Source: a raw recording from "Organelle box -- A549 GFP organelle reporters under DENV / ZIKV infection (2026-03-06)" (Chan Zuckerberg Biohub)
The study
Live A549 human lung adenocarcinoma cells, each well carrying one GFP-tagged organelle marker, were imaged in 3D every 6 h on a spinning-disk confocal under Dengue virus, Zika virus or no infection (two uninfected wells). The collection allows organelles to be compared across conditions. For this marker there are 9 Dengue fields (well C6), 8 Zika fields (D6) and 17 uninfected fields (A6, B6).

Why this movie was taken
It is one field of the Dengue well, not chosen for what it shows. Left panel: GFP-tagged PEX3, a peroxisome marker, as a maximum projection that may not span the whole cell depth, gamma 0.7, fixed contrast; the brightest parts can saturate. Right panel: label-free phase of the same field, one plane. There are only 4 frames, at 0, 6, 12 and 18 h after the first; filming began a few hours after virus was added, and the dose is not given. Scale 0.353 µm per pixel. No channel shows which cells are infected. Cells can move, divide or detach unseen between frames. Bleaching, drift and focus are uncorrected. Fields of one well may overlap and are not independent replicates.

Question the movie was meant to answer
Do the distribution, number or brightness of PEX3-labelled peroxisomes, or the shape and number of the cells, change over 18 h in a Dengue-exposed well, and does any change differ from the uninfected and Zika wells?

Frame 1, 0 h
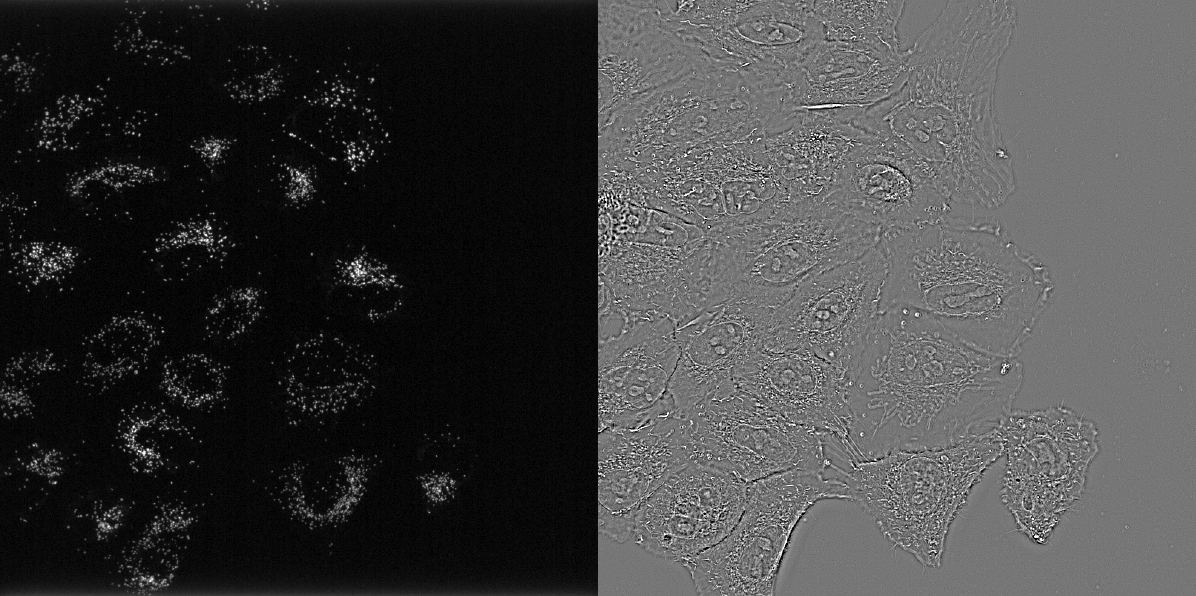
These A549 cells form the margin of an epithelial sheet, and each carries many small peroxisomes marked by GFP-tagged PEX3. PEX3 sits in the peroxisomal membrane, where it docks PEX19, the carrier that delivers newly made membrane proteins. Peroxisomes oxidise very-long-chain fatty acids, make ether-lipid precursors and break down peroxide. They also host MAVS, which relays RNA-virus detection into interferon responses. In other work, dengue and Zika capsids bind PEX19 and infected cells have fewer peroxisomes, but Zika capsid lowers their number even without that binding, and dengue grows poorly in cells without peroxisomes [PMC8874546]. The experiment can test whether the peroxisome population changes here.

At this point the peroxisomes are separate puncta with little diffuse signal, so most detectable PEX3 appears to be on organelles. They surround the nucleus as rings or crescents in many cells and gather into a tight juxtanuclear cluster in a few, probably reflecting microtubule organisation and cell shape. The thin outer lamellae hold few. Most cells are flat and attached, with clear nuclei and nucleoli; a large edge cell shows fibres likely to be actin bundles, and one cell touches the sheet only at a corner. One cell inside the margin has a compact, high-contrast nucleus, possibly very early mitosis or stress, since nucleoli and nuclear outline remain visible. A coarsely granular cell at the inner field border already looks unhealthy. Virus was added hours earlier, so this is not a pre-exposure baseline, and cell-to-cell variation cannot be read as infection.

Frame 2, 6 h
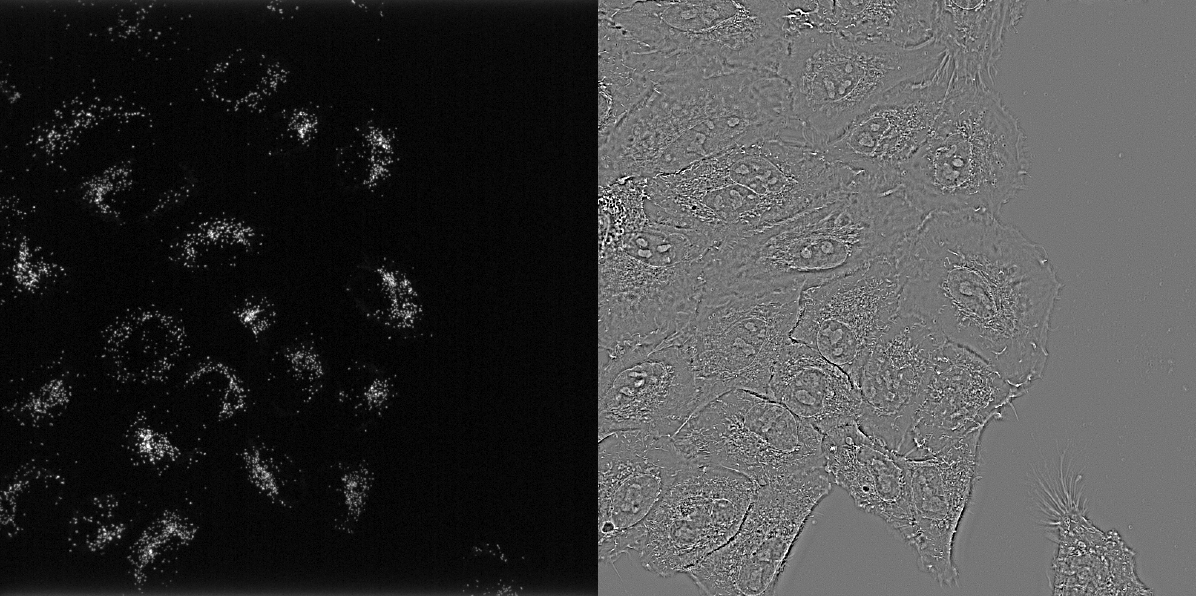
The sheet is reorganising by crawling and probably by division, and peroxisomes are drawing closer together inside many cells, with no sign of widespread cell damage. Where two broad margin cells sat, with peroxisomes in a wide ring and a wide crescent, there are now two pairs of smaller, narrower cells, each with a tighter peroxisome cluster. Division would explain this, with daughters inheriting shares of the organelles, but the unseen 6 h also allow neighbours to have moved in. Division is not the whole story: farther inside, a scattered group and an open crescent have become juxtanuclear clusters in what look like the same cells, and a closed ring has opened to an arch. The typical radius of a peroxisome group falls from about 6.9 to 6.3 µm, as inward transport along microtubules would produce. The earlier compact nucleus is gone and ordinary interphase cells occupy that area, compatible with mitosis but not proof.

In two margin cells, peroxisomes lie mainly between nucleus and free edge; in one they previously lay mostly beside another face of the nucleus. The microtubule array may be reorienting with migration. A detached cell, probably the one that touched the sheet only at a corner, trails retraction fibres pointing back to it, consistent with crawling away.

PEX3 remains punctate and its total signal is nearly unchanged, so peroxisomes are moved more than lost. Cells mostly stay flat and attached, so any early infection is not visible here.

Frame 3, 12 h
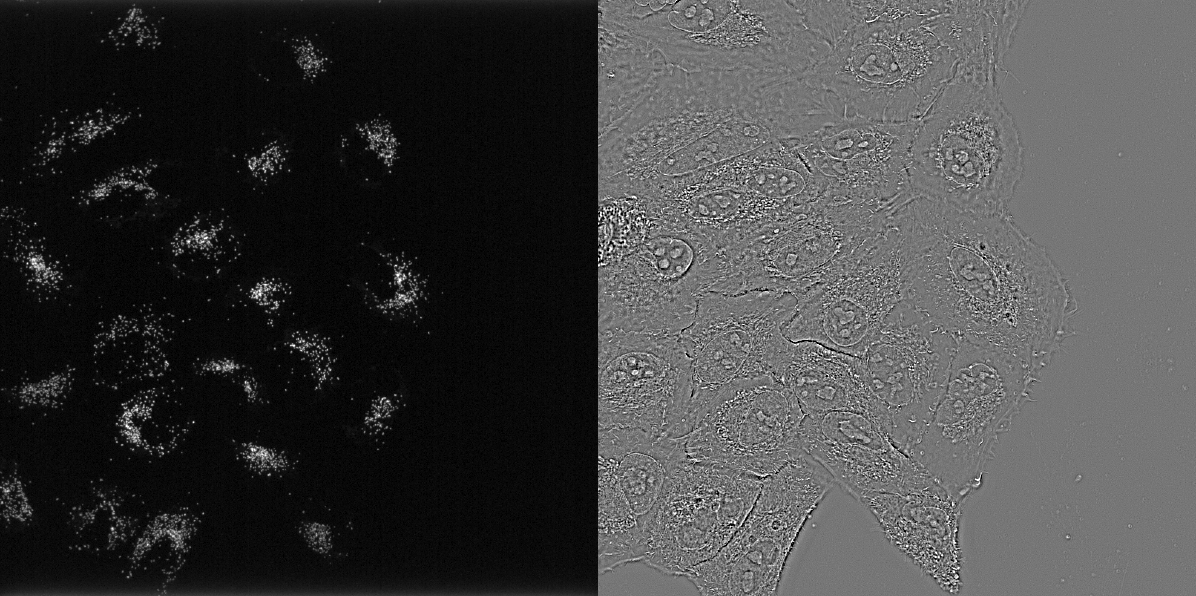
The peroxisomes are still being rearranged cell by cell rather than lost, with a net pull inward. One crescent has drawn in to a juxtanuclear cluster with a sparse ring left around the nucleus, and near the top a cell with a wide ring, probably the same cell, now holds a compact cluster on its marginward side. Two others went the opposite way, from cluster to open crescent, while one broad ring persists. The balance favours compaction, because the typical group radius is now about 5.6 µm. Microtubules and their motors following nuclear position and cell shape would give such mixed changes, but so could an infection reaching some cells before others; the movie cannot separate these.

The large edge cell keeps its peroxisomes between nucleus and free edge, supporting stable polarity there. A neighbour has spread into a flatter cell, the lower margin pair has shifted, and the detached cell has left the field.

PEX3 stays punctate at similar brightness. The coarsely granular cell at the inner field border has been there since 0 h, so stress or slow death is likelier than mitosis, but infection cannot be assigned to it.

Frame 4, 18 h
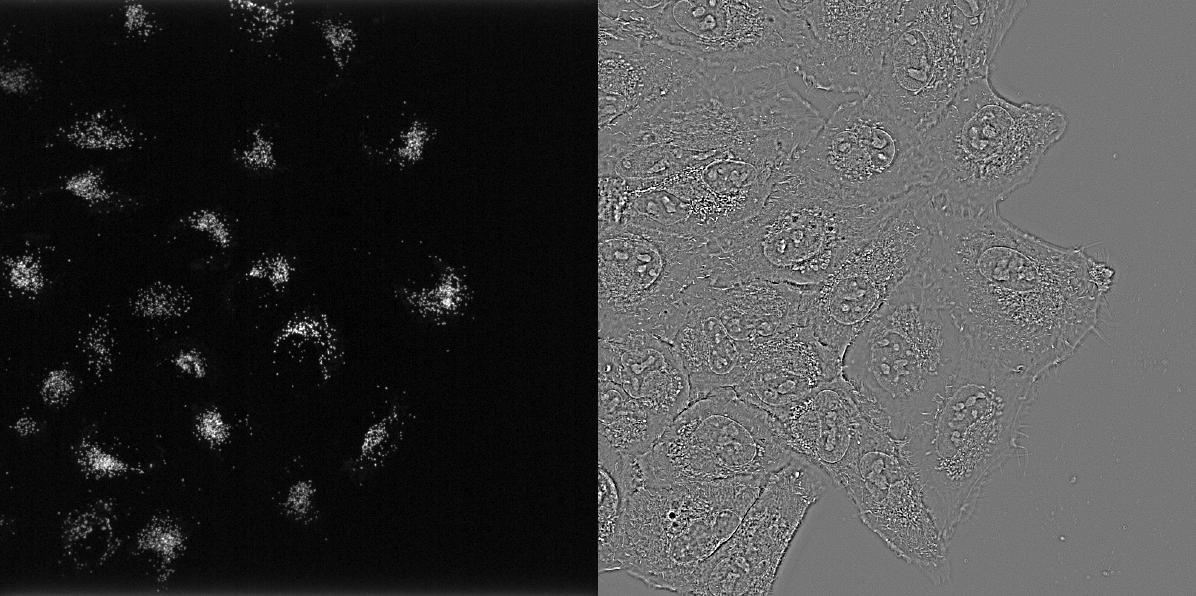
Peroxisome compaction is now plain across the field: most cells hold one tight, one-sided cluster, and the typical group radius has dropped to about 4.8 µm. Total PEX3 signal is slightly higher, so the organelles have been gathered rather than destroyed. The sheet is also probably proliferating. The broad-ring cell inside the margin is gone. In its place are two cells with adjacent nuclei and sparse peroxisome groups on their outer sides, and near the field's inner border one cluster has likewise given way to two unequal ones. Division would explain both, though mitosis fell unseen between frames. Sharing organelles between daughters lowers peroxisomes per cell without any viral effect, so counts should be compared per cell area.

The neighbouring crescent has contracted to one side of its nucleus, while another cell's peroxisomes now arch more widely over its nucleus, so positioning remains cell-specific. Two margin cells have pushed protrusions roughly 20 µm into free space, one blunt and one pointed with a ruffled tip, while the edge between them has not advanced. Their peroxisomes lie on that side of the nucleus, probably following a polarised microtubule array.

The granular cell at the inner border has dwindled, and a neighbour's nucleus lies close by, as if a failing cell were being cleared or displaced. Other cells stay attached. The inward gathering could reflect cell shape, division or infection; because infection is unmarked, this field alone cannot say which.

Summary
Peroxisomes in these A549 cells carry PEX3 in their membranes. Microtubules with kinesin and dynein are known to position them [PMC5888202], and division shares them between daughters [PMC2633614]. At 0 h each cell held many separate puncta, mostly in wide rings or crescents, with a few juxtanuclear clusters. By 6 h two broad margin cells had been replaced by two pairs of smaller cells, probably by division, although neighbours could have moved in, and several interior groups had tightened. A detached cell trailed retraction fibres and was gone by 12 h. At 12 h some crescents had tightened while other clusters had opened. By 18 h a broad-ring cell had given way to smaller cells with sparser peroxisome groups, and two margin cells had pushed out protrusions with peroxisomes on that side of the nucleus. Individual changes went both ways, but the field moved steadily toward compact clusters: the typical radius of a peroxisome group fell from 6.9 to 6.3, 5.6 and 4.8 µm. PEX3 stayed punctate throughout, and most cells remained flat and attached.

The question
Partly. Peroxisome distribution changed clearly, from wide rings to one-sided clusters. Total PEX3 signal rose only about 10%, so there is no sign of wholesale peroxisome loss. Fewer puncta could be resolved at 18 h, but crowding in a projection merges them, so number is unsettled. The field held roughly two dozen peroxisome groups at both ends, and the sheet covered about 70% of it throughout, so divisions added few cells overall. Several cells became smaller or extended protrusions, without widespread rounding.

In three uninfected fields sampled for comparison, clustering changed little (radius 7.7 to 7.1, 6.9 to 6.3 and 7.2 to 6.1 µm), while the sheets spread from about two thirds of the field to 90% or more. A second Dengue field (7.0 to 6.1 µm) and one Zika field (6.7 to 6.3 µm) have radius changes that overlap the uninfected ones, but a second measure, the share of peroxisome signal lying close together, rose in both and not in the uninfected fields. The second Dengue sheet also kept spreading, from 74 to 87%. Tighter clustering in virus wells is therefore a lead. It is not proof: these are few fields from single wells, cell density differs, infection is unmarked, and the first frame is already after exposure.

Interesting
1. Peroxisomes cluster much more tightly by 18 h, more than in any other field compared. Smaller daughter cells or altered microtubule transport could draw them inward. So could infection, since Zika virus gathers ER into large perinuclear replication compartments in other work [PMC10754076], which might carry or crowd peroxisomes. I am fairly sure of the trend here and unsure of its cause. Measure peroxisome distance from the nucleus per cell area in every field of all conditions, with viral antigen staining, an ER marker and microtubule disruption.

2. The large margin cell keeps its peroxisomes mostly toward free space from 6 to 18 h, as its edge becomes pointed. Its microtubule array may be stably polarised toward migration. I am fairly sure of the position but not the mechanism. Image centrosome and microtubules together with PEX3, and compare edge with interior cells.

3. A coarsely granular cell at the field border is present from 0 to 12 h and much reduced at 18 h, as neighbours occupy the area. It could be a dying cell being extruded or cleared, with damage that began before filming. I am unsure, because part of it lies outside the field. Test with frequent imaging, a caspase reporter and viral antigen staining.

